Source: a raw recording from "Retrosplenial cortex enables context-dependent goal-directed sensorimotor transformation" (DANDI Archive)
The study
Thirsty head-fixed mice learn to lick for water within 1 s of a 3 ms whisker deflection, but only during one of two background noises; licking after a 10 ms tone is always rewarded. The authors ask how context changes cortical activity from sensation to movement.

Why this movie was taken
One control recording of many. Awake mouse PB195, left dorsal cortex through cleared skull, widefield; no single cells resolved. The marker, tdTomato (line inferred), is calcium-insensitive: changes reflect blood, movement or stray light. A blue laser visits one site per trial (probably no ChR2). One dF/F panel, -2.6% (black) to +5.8% (white), relative to each pixel's 25th percentile; no haemodynamic, motion or bleaching correction. Anterior right, lateral up, midline at bottom; top right corner is outside the brain. Pixels 27.8 µm before 2x enlargement. Four 5 s trials are joined, so the picture jumps every 5 s; 0.1 s per frame (5 raw averaged). Whisker-rewarded pink noise. Events (laser x, y from left, top): 1.0 s tone, lick ~1.7 s, water, laser 1-2 s (61%, 31%); 6.0 s whisker, lick ~6.5 s, water, laser 6-7 s (94%, 74%); no-stimulus trials without lick response at 11.0 s, laser 11-12 s (72%, 89%), and 16.0 s, laser 16-17 s (61%, 60%). Other movements are unlisted.

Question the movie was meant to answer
Without a calcium signal, does brightness change around stimulus, laser or licking, and if so where and when?

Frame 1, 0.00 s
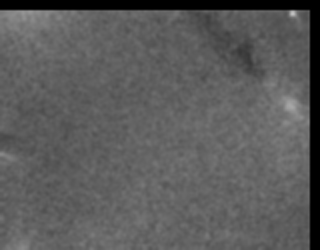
The tissue is the left dorsal cortex of an awake mouse, spanning visual areas posteriorly, somatosensory areas laterally and motor areas anteriorly, with pial arteries and veins running over it. A whisker deflection or tone normally engages sensory cortex first, then frontal and motor areas as the animal prepares to lick. Active neurons and astrocytes also dilate nearby arterioles, and in other cortical imaging the resulting blood inflow develops over about a second.

tdTomato does not sense calcium, so spiking cannot brighten it directly. Haemoglobin absorbs excitation and emitted light, so more blood should dim the tissue and less should brighten it. Licking can also shift the brain or stir facial muscle, and the laser may add stray light. The coming tone, lick and water will test how large these non-neuronal signals are.

One second before the tone, tdTomato across the cortex is nearly even and close to baseline, with no area standing out, although this cannot show whether its neurons are quiet. The exceptions lie at the margins: a dim strip along the anterolateral border, a brighter patch near the anterior edge, and adjoining dim and bright bands posteriorly. Such pairing at edges suggests a slight displacement from the usual position, though local blood volume could contribute; one frame cannot separate them.

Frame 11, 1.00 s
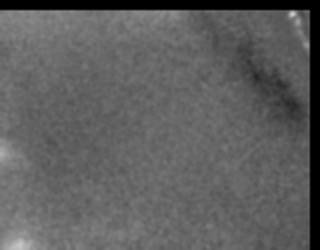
The head or brain has probably shifted slightly, or facial tissue beside the cortex has moved, right at tone onset. Through 0.9 s the margins changed little, the anterolateral dim strip fading slightly while its bright neighbour persisted. In the frame that begins with the tone, that bright patch gives way to a long dim band along the anterolateral border, a bright line appears outside the brain, and spots at the posterior and posteromedial margins brighten.

These changes develop within about 0.1 s, far faster than the roughly one-second blood inflow seen elsewhere, and opposite signs appear together at distant edges, which supports the earlier displacement reading. Stray laser light could add brightness but would not by itself darken the border, and no spot stands out at the laser site. The lick is still about 0.7 s away, so this could be a tone-evoked startle or early orofacial movement; because the laser starts with the tone, a reaction to the flash is also possible. Most of the interior cortex, including somatosensory areas, stays near baseline.

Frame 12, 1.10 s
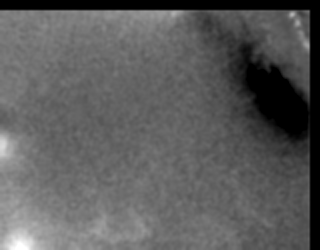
The mouse is probably making a fast orofacial or eye movement, such as a startle or blink, that disturbs tissue at the anterolateral edge of the brain. In 0.1 s the faint dim band there becomes a broad patch darker than the display floor (below -2.6%), fading gradually into frontal cortex but ending sharply on its outer side. The two posterior marginal spots brighten together with it, and a weak patch rises near the posterior midline.

That is too steep for the slow blood inflow described earlier. A rigid shift of the whole head now looks less sufficient than I first suggested: the interior shows no clear paired vessel edges, and the line outside the brain hardly changes. Local tissue movement, or brain shifting under the skull, fits better. The laser site shows no spot, and added light would not darken this border. The lick is still 0.6 s off; tone and laser began together, so the no-stimulus laser trials will help separate them.

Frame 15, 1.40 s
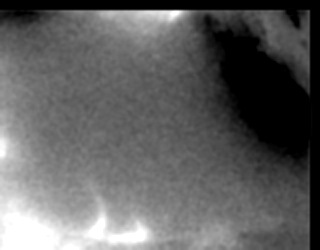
The mouse is probably still moving before the recorded lick, and the movement now reaches the vessels near the posterior midline. The weak patch I noted there resolves into two curved branches joining a strip along the midline, probably veins draining toward the sagittal sinus. They brighten by 1.2 s, ease slightly, then become brightest at 1.4 s, as expected if veins are squeezed and hold less haemoglobin, or if they shift against the skull. In other mice, licking, chewing and the start of locomotion are reported to move the brain relative to the skull (PMC12119086).

The anterolateral dark zone follows a different course: it holds until 1.2 s, widens abruptly by 1.3 s, then stays nearly constant. At that step the lateral margin brightens, the posterolateral corner dims, and the line outside the brain turns dark, so non-brain tissue or the whole head also moves. Central cortex stays near baseline, and the laser site shows no local spot.

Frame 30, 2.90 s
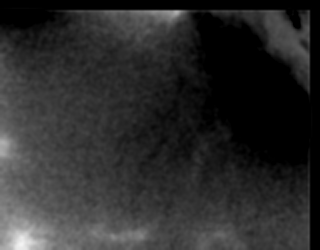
Central cortex now dims, and the speed of the fall suggests that movement and blood are mixed in it. tdTomato there rises slightly to 1.9 s, just after the lick, then falls in two steps of about 1.5%, from 2.0 to 2.3 s and from 2.6 to 2.9 s. Blood inflow would hardly build up in 0.3 s, and both steps coincide with movement elsewhere. The anterolateral dark zone, which had shrunk by 1.9 s around licking, re-expands during the first, and the posterior midline vessels fade sharply during the second. Frontal and lateral cortex dim first, while medial and posterior cortex stay near or above baseline until about 2.7 s, so this is not an even filling of the dorsal cortex. Extra haemoglobin after arousal and licking may still add a slower fall, and a fine vessel that turns dark in central cortex at 2.7-2.8 s would fit a fuller vessel.

A thin bright line crosses frontal cortex from 2.0 s and blurs by 2.9 s. The dark edge beside it at 2.0 and 2.6 s fits a pial vessel shifted sideways better than a narrowed one. Loss of laser light at 2.0 s should cut brightness in a single frame rather than over 0.3 s, and the laser site still shows no spot.

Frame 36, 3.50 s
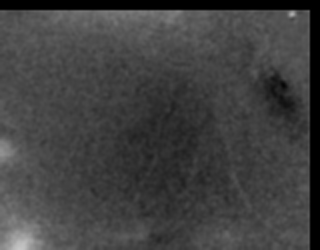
The displaced tissue at the anterolateral edge is now probably relaxing back to its usual position as the movement winds down. The dark zone holds until 3.0 s, shrinks quickly by 3.2 s, then more gradually to a small remnant at the brain's outer border by 3.5 s. The bright lateral margin and the dim posterolateral corner fade over the same half second, so one mechanical cause probably links them; the midline strip had nearly gone by the start of it. The posteromedial spot still flickers, and a thin vessel-like line again crosses frontal cortex, so small movements or vessel shifts continue.

Central cortex behaves differently: a broad, soft-edged area there stays below baseline while posterior and lateral cortex move back toward it. Lingering extra blood, about 2 s after the lick, fits this best, though residual tilt or defocus is possible. Part of the earlier dimming has cleared along with the movement signal, which supports its mixed origin.

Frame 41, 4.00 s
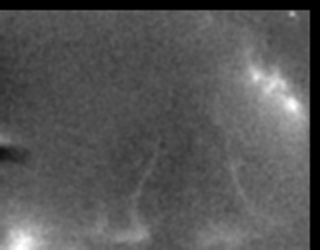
The anterolateral tissue does not settle. It swings past baseline the other way, probably because the mouse makes a new face or body movement, so my reading of movement winding down was premature. The dark remnant is replaced within 0.1 s by two small bright spots, which weaken slightly at 3.7 s and then grow into a strong, branched band along the border by 4.0 s. At the posterior margin the bright spot turns dark in that same first 0.1 s. Such fast, opposite reversals at distant edges fit displacement far better than blood flow, and the laser has been off since 2.0 s.

Two thin vessels, probably pial veins, brighten at 3.6 s, fade, then return by 4.0 s, the more posterior one joining the midline patch. With no clear dark partner alongside, narrowing or emptying is as plausible as a sideways shift. Central cortex recovers toward baseline from 3.7 s, consistent with extra blood draining, though this overlaps with the new movement.

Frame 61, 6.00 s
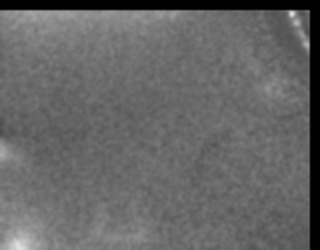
Blood may be draining from medial and central cortex late in the tone trial, but not from the whole dorsal surface. Central cortex climbs to about 1.5% by 4.9 s, more than 2 s after laser offset, while the lateral margin darkens from 4.0 s to about -1.4% by 4.5 s. Opposite changes on the two sides also fit a slow tilt of the brain or head. Three curved medial vessels, probably pial veins, lengthen and sharpen after the anterolateral band has collapsed, within 0.1 s of its 4.0 s peak. That different time course favours narrowing or emptying of veins over the sideways shift I had left open, although slow displacement remains possible.

At 5.0 s the join to the whisker trial replaces this state, so the veins' sudden disappearance is not physiology. The new pre-stimulus cortex is nearly even, with a modest anterolateral band that lasts to 5.9 s.

By 6.0 s that band has faded, the posterior edge pair has shifted and the line outside the brain has lit up, as at tone onset. Its recurrence makes a tone-specific startle less likely; whisker-evoked movement or scattered laser light could each contribute. No spot marks the frontal laser site, and somatosensory cortex shows no local response yet, as expected without a calcium sensor.

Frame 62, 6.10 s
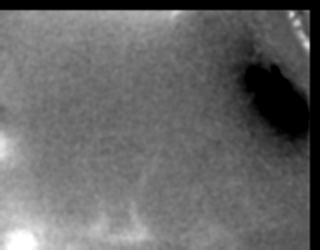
The mouse probably makes the same kind of fast facial or startle-like movement as in the tone trial, again displacing tissue at the anterolateral edge of the brain. Within 0.1 s of the whisker deflection, the nearly even border there falls below the display floor, sharp on its outer side and fading into frontal cortex. That is too fast for blood inflow, and the lick is still about 0.4 s away.

The same edge darkens although the stimulus is different and the laser has moved to a frontal site, where no spot appears. This weakens a local laser effect, but both trials share laser onset, so a reaction to the flash itself remains possible.

Posterior marginal spots and the lateral margin brighten together with it, and faint branches of the midline vessels appear, probably squeezed or shifted veins. Whisker somatosensory cortex shows no distinct focus, as expected this early without a calcium sensor.

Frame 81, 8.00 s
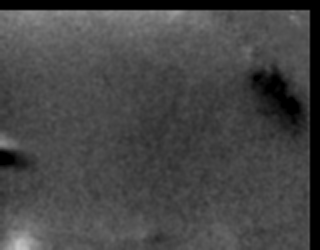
Two processes separate again in the whisker trial: fast tissue displacement peaks around the start of licking, then blood probably fills central cortex. By 6.4 s, just before the recorded lick, the anterolateral dark zone has widened sharply, and the posteromedial margin and midline veins have brightened with it. The dark zone eases from 6.6 to 6.9 s while the veins brighten again, so they do not simply follow it. A second push from 7.0 to 7.2 s re-darkens the border and brightens the posterior margin and veins, before all mostly collapse between 7.4 and 7.7 s. This second push begins as the laser goes off, as did the re-expansion at 2.0 s; a reaction to the light ending is possible, but two trials could coincide by chance. The zone outlasts laser offset by at least 0.4 s, so direct laser light cannot sustain it.

Central cortex instead dims gradually and stays below baseline at 8.0 s, after most of the displacement has cleared, while lateral cortex is less affected. This repeats the tone trial's delay of about 2 s after the stimulus, so haemoglobin inflow linked to arousal, licking or reward fits better than a whisker-specific response.

Small movements continue: the posterior edge's dark-bright pair at 6.7 s has the opposite order at 8.0 s, probably opposite shifts, and the posteromedial spot rebrightens.

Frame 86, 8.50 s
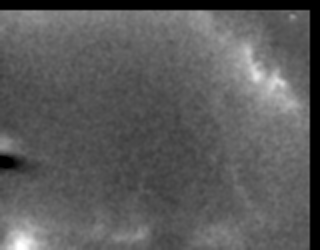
The anterolateral tissue again overshoots its usual position, probably as the mouse's face or jaw changes posture late in the lick response. The dark remnant vanishes within 0.1 s, becomes a bright band along the border by 8.2 s, weakens through 8.4 s, then jumps to its strongest at 8.5 s. The tone trial also reversed nearly 2 s after its lick, but two trials cannot show whether the lick, the stimulus or chance posture sets that delay. The laser has been off for over 1 s.

Here the posterior dark-bright pair barely changes while the anterolateral edge swings, which favours local tissue movement over a rigid head shift. The posteromedial spot and a patch near the midline brighten by 8.2 s and stay bright, and a thin frontal line, probably a pial vein, appears from 8.3 s. Narrowing or displacement could explain both.

Central cortex remains dimmest through 8.2 s, then brightens slightly by 8.5 s. Extra blood may be starting to drain, but this overlaps with the movement.

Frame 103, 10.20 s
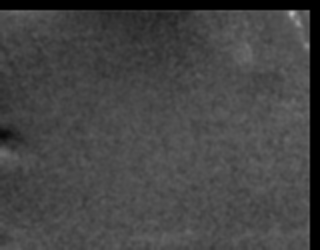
Blood may again be draining from medial and central cortex late in the whisker trial, repeating the tone trial's sequence. Central cortex brightens from 8.8 to 9.6 s, about 2-3 s after the lick, while three medial vessels, probably pial veins, lengthen and sharpen toward the midline. The lateral margin instead darkens from 8.8 s, to about -1.3% by 9.4 s, so a slow tilt could contribute. The anterolateral band follows neither: it flares above the display ceiling at 8.6 s, collapses within 0.1 s, then flares more weakly between 9.1 and 9.7 s, as repeated brief face movements might produce. That mismatch favours narrowing or emptying veins over a rigid shift, and two different stimuli point to licking, reward or arousal as the shared cause. By 9.9 s cortex, veins and band all dim, perhaps as blood returns or posture changes.

The join at 10.0 s replaces the sharp veins. In the new no-stimulus trial faint medial vessels remain at 10.1 s, then vanish by 10.2 s as medial cortex dims by more than 1%, leaving nearly even cortex with a dim lateral patch. The line outside the brain is already lit 0.8 s before the laser, so that line needs neither stimulus nor laser; head or face position is likelier.

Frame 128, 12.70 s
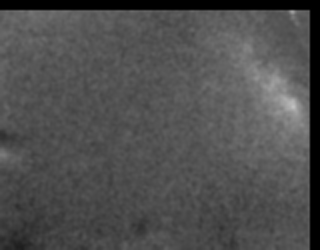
The cortex dims abruptly and then recovers over about a second, with no stimulus or lick response to drive it. Between 10.2 and 10.3 s, before the laser, most of the cortex darkens, most steeply toward the posteromedial corner, and by 10.6 s three curved medial veins stand out dark where they earlier brightened. Fuller veins absorbing more light would explain the vein contrast. A fall this abrupt is too fast for arteriolar inflow, and the anterolateral border brightens meanwhile, so brain movement or a posture-related rise in venous pressure probably starts it. The recovery from 10.5 s is slow enough for blood draining.

The veins fade by 11.0 s as cortex brightens, most strongly at 11.4 s, then dims by 12.3 s. Scattered laser light could contribute, but no step accompanies laser onset or offset, tissue outside the brain does not brighten with it, and the medial frontal laser site shows no spot.

No anterolateral dark zone forms, so the laser alone did not evoke it here, which favours stimulus- or lick-related movement in the earlier trials. The bright anterolateral band, however, arises by 10.6 s, nearly vanishes at 12.1 s as the line outside the brain brightens, and returns by 12.7 s. It therefore needs no lick, and ordinary face or posture changes probably suffice.

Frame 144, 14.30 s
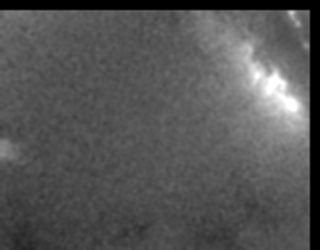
The mouse probably makes a spontaneous face or posture movement, with no stimulus or recorded lick response to prompt it and the laser off since 12.0 s. The anterolateral band stays moderate and almost steady through 14.0 s, dips at 14.1 s, then by 14.3 s brightens into branched patches above the display ceiling (over +5.8%). With the dip, the line outside the brain lights up and the bright half of the posterior edge pair strengthens; by 14.3 s its dark half has gone. Blood volume would not alter these separate places together so quickly, and the change outside the brain points to head or non-brain tissue movement as well. The border goes bright, not dark as after tone and whisker, so the tissue probably moves the opposite way.

The posteromedial corner swings with it: dim at 14.0 s, it rises by about 3% to above baseline at 14.2 s and is dim again at 14.3 s. A swing of that speed fits displacement better than veins filling and emptying. Central cortex stays close to baseline.

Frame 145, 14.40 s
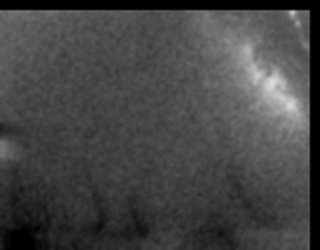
The spontaneous movement is probably already reversing at the anterolateral edge, while the veins near the midline fill or are displaced. Within 0.1 s the border patches fall from above the display ceiling to moderate brightness without sliding along the border, and the dark half of the posterior edge pair returns. Such a quick rise and fall fits a brief twitch of face or posture.

Medial cortex does the opposite of settling: several branches, probably pial veins, darken toward the midline, and the posteromedial corner drops below the display floor. That is too fast for arteriolar inflow. A posture-related surge in venous pressure, or the brain shifting under the skull, fits better, as in the dark-vein episode at 10.6 s. The dimming deepens as the border fades, so the two places do not simply mirror one rigid shift. Central cortex dims too, by about 0.6% against 1.2% near the midline, so the disturbance is strongest medially but not confined there.

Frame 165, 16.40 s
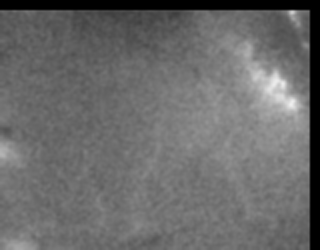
Before the join, the cortex stays dim after the movement rather than dimming further: central cortex at 14.7 s is about where it was at 14.4 s, while the dark vein branches blur and the border fades. Only the lateral margin keeps darkening, which slow blood inflow or settling tissue could explain.

The join at 15.0 s resets this state. In the new no-stimulus trial, cortex brightens gradually from 15.1 to 15.7 s, before the laser, so a spontaneous fall in blood volume is likely. By 16.4 s the brightening is strongest in frontal and central cortex, while the lateral margin has dimmed. The laser site lies within this broad patch but shows no distinct spot, and tissue outside the brain does not brighten generally; scattered light could still add a little.

The anterolateral band changes little until 16.1 s, then brightens sharply by 16.4 s, probably from another face or posture movement. A reaction to the laser is possible, but the same band flared at 14.3 s without it. No dark zone forms, again linking that zone to stimulus- or lick-related movement.

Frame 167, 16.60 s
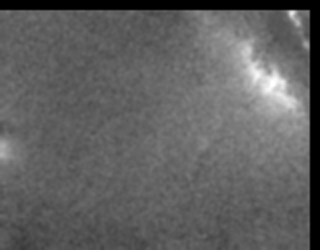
The mouse probably makes another brief twitch of the face or posture, without a stimulus or lick response. The anterolateral border flares above the display ceiling by 16.5 s, then falls back by 16.6 s to nearly its earlier brightness, keeping roughly the same branched outline. The laser stays on until 17.0 s, so steady scattered light cannot explain the rise and fall, although a startle to the laser remains possible.

As the border relaxes, medial and posterior cortex dims. The posteromedial spot, bright through 16.5 s, gives way to tissue darker than its surroundings, and a faint medial line, probably a pial vein, disappears. The twitch at 14.3-14.4 s had the same sequence, which supports a link between movement and a rapid rise in venous pressure, or brain displacement under the skull. Here the dimming is diffuse, without distinct dark vein branches, so vein filling is less certain. Central cortex also loses some of its earlier brightening, too quickly for arteriolar inflow alone.

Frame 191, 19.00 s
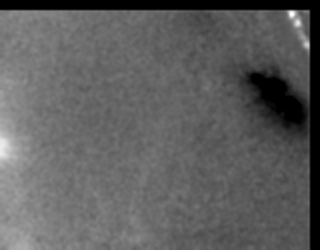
The mouse probably makes a spontaneous face or jaw movement that displaces the anterolateral tissue in the direction seen after tone and whisker. Within 0.2 s, from 18.8 to 19.0 s, the bright branched border drops below the display floor, while the posterior marginal spot and posteromedial cortex brighten and the line outside the brain lights up. That is the earlier task-trial pattern, but with no stimulus and the laser off since 17.0 s. I was wrong to link the dark zone specifically to stimulus- or lick-response movement: it needs neither stimulus nor laser, although an unlisted spontaneous lick could be the cause.

Beforehand, the border brightened again by 16.7 s, stayed high to a peak at 17.0 s and relaxed by 17.4 s, so the twitch at 16.5 s was not isolated. Cortex then brightened broadly until 18.2 s and dimmed slightly by 18.6 s, with the border nearly steady. This slower swing fits blood draining and partly returning, and direct laser light cannot explain it.

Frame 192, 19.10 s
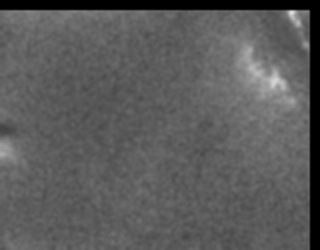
The displaced anterolateral tissue springs back within 0.1 s, so the mouse probably made one short face or jaw movement. The zone below the display floor disappears, and the branched bright band returns along the same border, much as it was before the movement. This looks like a return to the earlier posture more than a new overshoot. The dark state lasted under 0.2 s, against about 2 s in both task trials, so its duration, rather than its presence, may mark the licking response.

Posteriorly, the marginal spot shrinks as its dark partner reappears, and posteromedial cortex falls back toward baseline, again linking distant edges mechanically. The line outside the brain stays lit, so not everything resets together, which argues against a purely rigid head shift.

Central cortex dims slightly, too quickly for arteriolar inflow. No dark veins appear, so posteromedial dimming here needs no surge in venous pressure, weakening my use of that explanation for the 16.6 s twitch.

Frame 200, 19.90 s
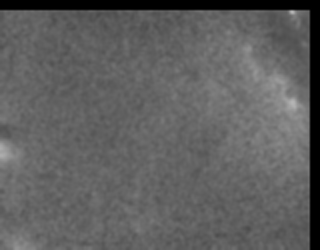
The spring-back I described at 19.1 s overshoots after all: the mouse's face or jaw probably recoils past its earlier posture, swings again, then settles. By 19.2 s the anterolateral border brightens and widens while medial cortex dims broadly, deepest at the posteromedial corner. At 19.3 s the medial dimming has mostly gone and the anterior end of the border turns briefly dark, before a weak band returns at 19.4 s. Arteriolar blood inflow would not come and go this quickly. The gradient at 19.2 s from bright lateral border to dark medial cortex, without distinct vein branches, fits a brief tilt or roll of the brain or head, though a venous pressure surge remains possible.

The border stays faint through 19.6 s, then partly rebrightens, mainly toward its anteromedial end, as the line outside the brain fades, so the tissue probably rests in a slightly different position. Central cortex recovers gradually to near baseline by 19.9 s; residual settling or slight blood drainage could explain this. With the laser long off, these swings show that calcium-insensitive signals can change substantially without stimulus or laser.

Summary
The dorsal cortex shows at least two overlapping non-neuronal processes: fast tissue displacement and slower change that is probably blood volume. tdTomato does not sense calcium, so neither reports spiking.

Within 0.1-0.2 s of tone (1.0-1.1 s) and whisker deflection (6.0-6.1 s), the anterolateral border darkened while distant margins changed with it, probably because the face or brain moved. The dark zone widened before or around licking, eased, re-expanded at 2.0-2.2 and 7.0-7.2 s, mostly cleared by 3.5 and 7.7 s, then reversed to a bright band by 4.0 and 8.2 s. Central cortex dimmed and stayed below baseline at 2.9-3.5 and 8.0-8.2 s. Part of this came in steps of about 0.3 s tied to movement (2.0-2.3, 2.6-2.9 s); the slower remainder fits extra haemoglobin. Central cortex and medial vessels, probably veins, brightened late in both trials while the lateral margin darkened.

Trials without stimulus or lick response were not quiet. Cortex dimmed abruptly at 10.3 s, medial veins were dark at 10.6 and 14.4 s, the border flared at 14.3 and 16.5-17.0 s, and it darkened at 19.0 s for under 0.2 s before swinging back and settling by 19.9 s. Jumps at 5, 10 and 15 s are joins.

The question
The movie answers partly. Brightness clearly changes without a calcium signal. After tone and whisker, the anterolateral and posterior margins change within about 0.1 s, before licking. Medial vessels and broad central cortex follow over seconds (1.4-3.5, 6.4-8.2 s). No focus appears in whisker cortex.

No spot or step marks any laser site, and changes continue after laser offset, so direct local laser light is not the main cause. A reaction to the flash starting or ending remains possible: the border also changed near laser offset (2.0, 7.0, 12.1, 17.0 s). In another laser recording of this mouse, the border darkened from 0.1 s after two whisker deflections, about 1 s before each lick, but not in two no-stimulus laser trials. In a third, without laser, it darkened for about 1 s with no recorded lick response. The border change therefore tends to follow the stimulus, but needs neither laser nor recorded lick. Movement and blood are inferred. Stimulus and laser start together here, only two trials contain lick responses, and spontaneous changes (14.3-14.4, 19.0-19.2 s) are fast and partly comparable in size, so stimulus, laser and lick effects cannot be fully separated.

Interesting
1. The border displacement begins within 0.1-0.2 s of the stimulus, about 0.4-0.7 s before the recorded lick, and lasts about 2 s in both lick trials, but under 0.2 s at 19.0 s. It could reflect startle, or jaw or face preparation; in other mice, licking and chewing are reported to move the brain under the skull (PMC12119086). Confidence is moderate for movement, low for its cause. Face video, jaw electromyography and stimulus trials without laser would test this.

2. Central cortex is dimmest about 1.2 s after the lick in the tone trial and 1.5-1.8 s after it in the whisker trial, while lateral cortex recovers sooner or is less affected. Licking, reward or arousal could raise blood volume there; facial and body movements are known to drive brain-wide blood signals (PMC8802326). Confidence is low to moderate, because fast movement steps and tilt overlap. Haemoglobin-sensitive reflectance, pupil tracking and unrewarded licks would help separate these.

3. Medial vessels brighten late in the lick trials (4.7, 9.6 s) but darken in the same places at 10.6 and 14.4 s, with little opposite-signed edge, which favours a change in blood content over a sideways shift. Veins near the sagittal sinus could empty and fill with posture or venous pressure, yet the abrupt onset near 10.3 s and the opposite lateral darkening leave room for tilt. Confidence is low to moderate. Vessel-diameter imaging with breathing, body-muscle and brain-motion recordings would distinguish filling from displacement.

